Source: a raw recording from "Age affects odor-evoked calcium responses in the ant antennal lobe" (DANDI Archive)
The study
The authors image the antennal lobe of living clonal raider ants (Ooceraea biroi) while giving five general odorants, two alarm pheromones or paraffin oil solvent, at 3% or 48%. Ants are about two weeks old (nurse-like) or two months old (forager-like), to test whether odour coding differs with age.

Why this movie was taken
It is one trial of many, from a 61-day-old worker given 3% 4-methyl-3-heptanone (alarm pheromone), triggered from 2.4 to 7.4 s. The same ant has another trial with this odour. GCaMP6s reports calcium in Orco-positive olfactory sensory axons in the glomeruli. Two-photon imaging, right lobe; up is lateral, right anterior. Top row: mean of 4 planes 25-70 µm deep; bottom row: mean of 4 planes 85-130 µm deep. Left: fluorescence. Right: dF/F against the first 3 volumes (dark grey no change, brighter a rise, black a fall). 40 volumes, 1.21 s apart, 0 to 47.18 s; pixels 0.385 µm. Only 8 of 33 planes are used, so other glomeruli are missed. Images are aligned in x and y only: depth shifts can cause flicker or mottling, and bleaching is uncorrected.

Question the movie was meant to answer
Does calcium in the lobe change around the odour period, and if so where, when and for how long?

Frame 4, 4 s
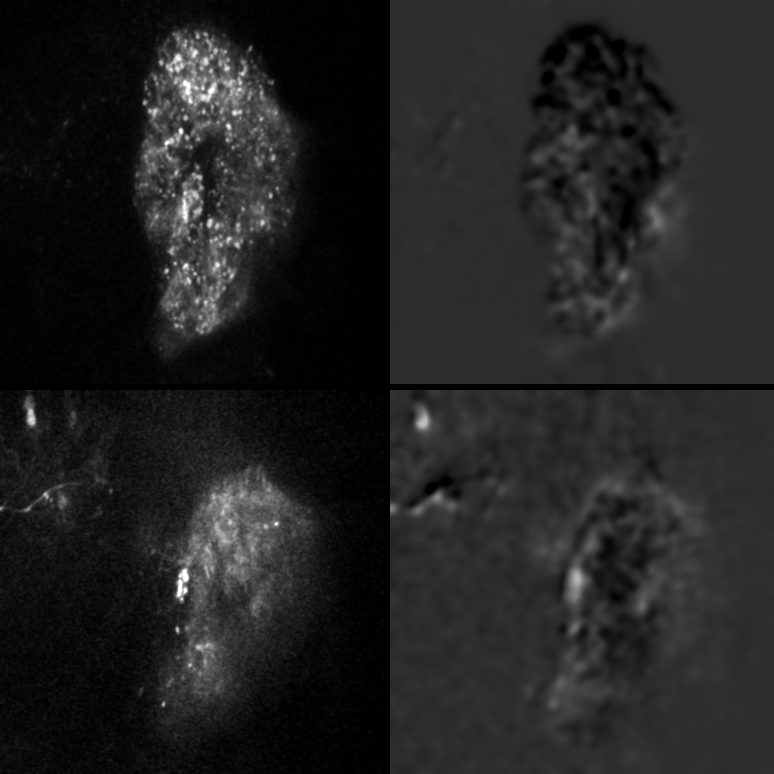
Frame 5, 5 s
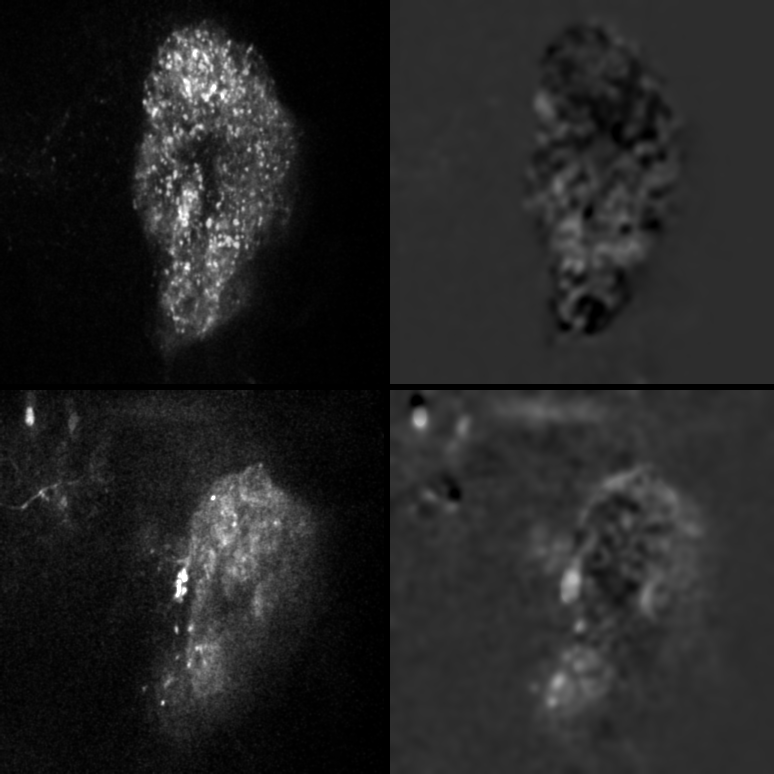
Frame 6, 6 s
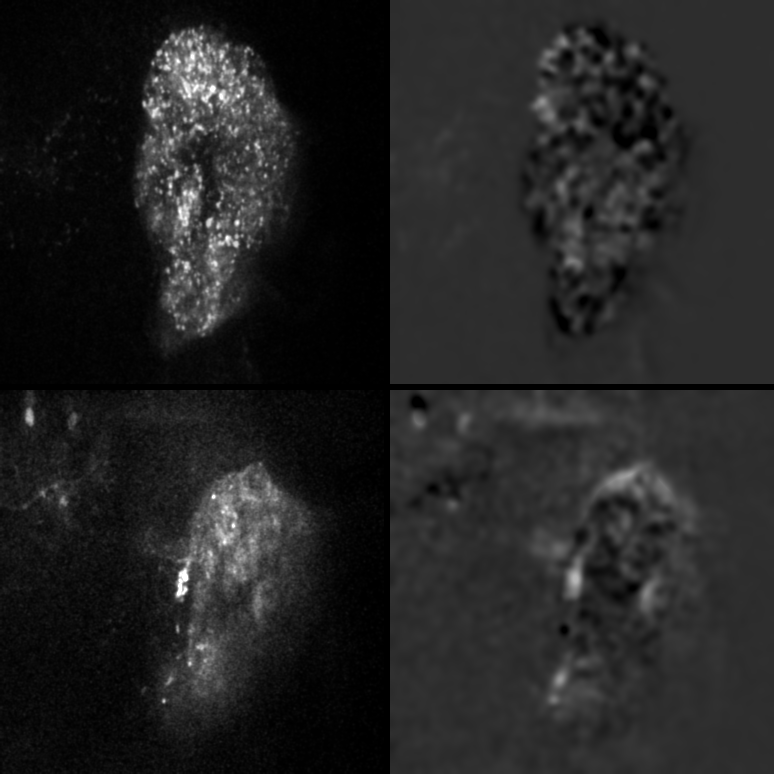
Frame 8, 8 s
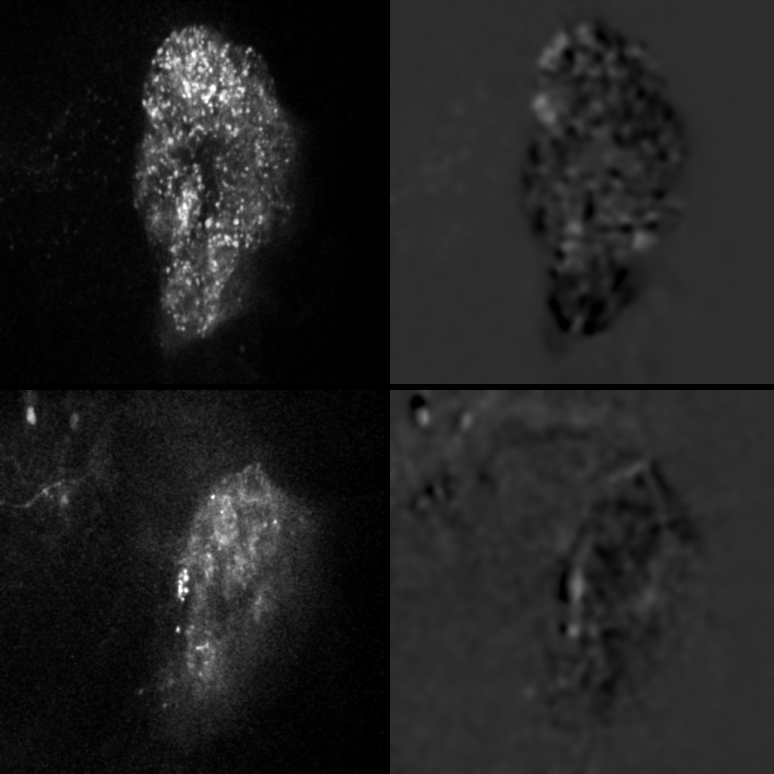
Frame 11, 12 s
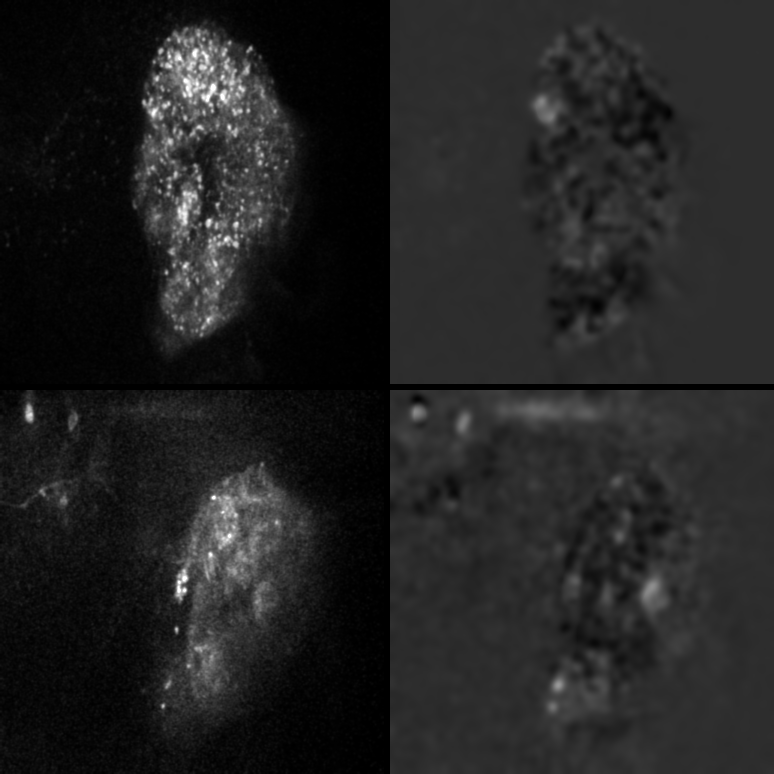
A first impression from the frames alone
Two separate glomerular regions rise together during the alarm-pheromone pulse. Seen: a crescent on the anterior side of the deep lobe from 4 s and a patch on the posterior superficial lobe from 5 s brighten during the trigger. Both hold their place while surrounding mottling changes, and both are still raised at 12-13 s. The notes record the same two places brightening in this ant's other trial with the odour, in stiller tissue, and no sustained rise there with ethylpyrazine. Established: in insects, axons sharing a receptor generally converge on one glomerulus. Inference: at least two receptor channels report 4-methyl-3-heptanone in this old worker, and neither is shared with ethylpyrazine. Motion begins at the same time, so amplitudes are insecure.

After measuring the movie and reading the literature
Alarm scent lights two spots in ant brain
In one old ant, two separate small spots in the brain's smell centre brightened on both of the alarm-scent trials checked and not in the same way on one trial of another scent, which agrees with the published finding that few such spots respond in old ants.

Two tests that would settle this could not be run: no solvent trial was offered, and the movie holds only averages of 4 planes, so depth registration is impossible. Plane averaging can in principle turn depth movement into a local brightening. Everything below concerns one 61-day-old ant.

Ant olfactory axons carrying a given receptor are generally expected to gather in a glomerulus, so a pheromone should light small fixed places. Two such patches brighten in 2 of 2 trials with 3% 4-methyl-3-heptanone. The superficial posterior patch exceeds its surroundings by more than 10% in 9 of 9 and 8 of 9 frames from 4.8 to 14.5 s; the deep anterior patch does so in 8 of 9 and 9 of 9. The broad crescent at 4 s is mostly the lobe edge moving.

The main movie alone would not suffice: other foci brighten too, and the deep patch is not its largest rise. The second trial has different mottling, yet the strongest rise shared by both trials at each depth falls on these places, beyond most displaced maps (p 0.00 to 0.017 across runs). Both survive lobe-wide component removal and local sideways registration.

In the ant's single ethylpyrazine trial the deep patch exceeds 10% in 0 of 9 frames and the superficial one in 4 of 9. That trial was stiller during the odour, so I also compared its frames moved by a similar amount: 0 of 24 for the deep patch, 7 of 30 for the superficial one. The deep contrast is therefore clean at 3%; the superficial one is a difference of degree. The measurement can see an ethylpyrazine response, since another old ant at 48% shows a large anterior deep one; whether that is the same place is unknown.

Seen: two repeatable local rises. Untested: that each is one glomerulus with one receptor, and that neither is shared with ethylpyrazine in general. Of two same-odour movies under other subject ids, 0 of 2 established the pair, because of movement.

The result is not new. The source paper, PMC11265976, reports sparse alarm-pheromone responses, a median of two responding regions in old ants for this ketone, and no ethylpyrazine activation of its six focal glomeruli. Its captions give these at 48%; figures and supplements could not be viewed, so a 3% example is all that is left over.

Both rises outlast the 5 s pulse, to about 34 s and 46 s in the main movie. In the second trial the late excess depends on subtracting dimming surroundings, so duration remains open.

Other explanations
1. Depth motion bringing brighter tissue into the plane average, as sole cause (about 8%; it surely adds to amplitude and makes the 4 s rim). For: motion starts at 3.6 s, the plane-averaged projection can create it, and z registration was impossible; A's excess co-varies with distance from baseline in trial 2 (r 0.59) and ethylpyrazine (r 0.45), though in the sense of falling when the lobe moves most. Against: the odour window of the ethylpyrazine trial is stiller than that of the main movie, so I compared all ethylpyrazine frames moved by a similar amount: B exceeds 0.1 in 0 of 24 (mean -0.02) and A in 7 of 30 (mean 0.05; above 0.2 in 1 of 30). Image correlation does not match the direction of depth shift, so this is not a full exclusion.
2. Valve, airflow or solvent (about 4%). For: no solvent trial. Against: ethylpyrazine trial uses the same delivery system and solvent and lacks B; Methods say ants were first screened for constant baseline under paraffin oil.
3. Two patches of one glomerulus or channel (about 5%, separate question): opposite sides and different depth ranges argue against; only the full stack decides.
4. Shared with ethylpyrazine: unlikely for B at 3%; not excluded for A (weak, one trial). At 48% another ant shows an anterior deep response of about 1.3 by 13-15 s, whose identity cannot be matched.

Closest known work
PMC11265976 (opened): same dataset, odour and age; old ants have about two responding regions to this ketone, and ethylpyrazine activates none of its six focal glomeruli. Left over here: a 3% example in one ant, unassigned to its named glomeruli; nothing new in kind.
Hart et al. 2023, 'Sparse and stereotyped encoding...' (an id from memory, PMC10334690, was tried and is not in the open collection; not opened): per the source paper it reported PGb and PGa in 90-day-old ants.
PMC13733831 (opened, 2,027 characters only; no passage matched alarm-pheromone terms): spontaneous activity in the developing ant olfactory system.
PMC9941220 (search listing only, not opened): identifies the alarm pheromone and behaviour.

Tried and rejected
Mottling alone: not supported by shared-peak, component-removal, local registration and similar-movement tests. The 4 s crescent as calcium: rejected as mostly motion. Extra deep foci in the main movie: not repeated in trial 2. Same pair in rec_16034395 and rec_16034362 (treated as a pair because baselines correlate 0.93; I did not see their subject ids): shared peaks changed place with method (p 0.00, 0.03, 0.03, 0.16), no matching pair; uninformative because of movement. My earlier argument that the ethylpyrazine trial moved equally during the odour window was wrong: it was stiller, and is replaced by the similar-movement comparison.

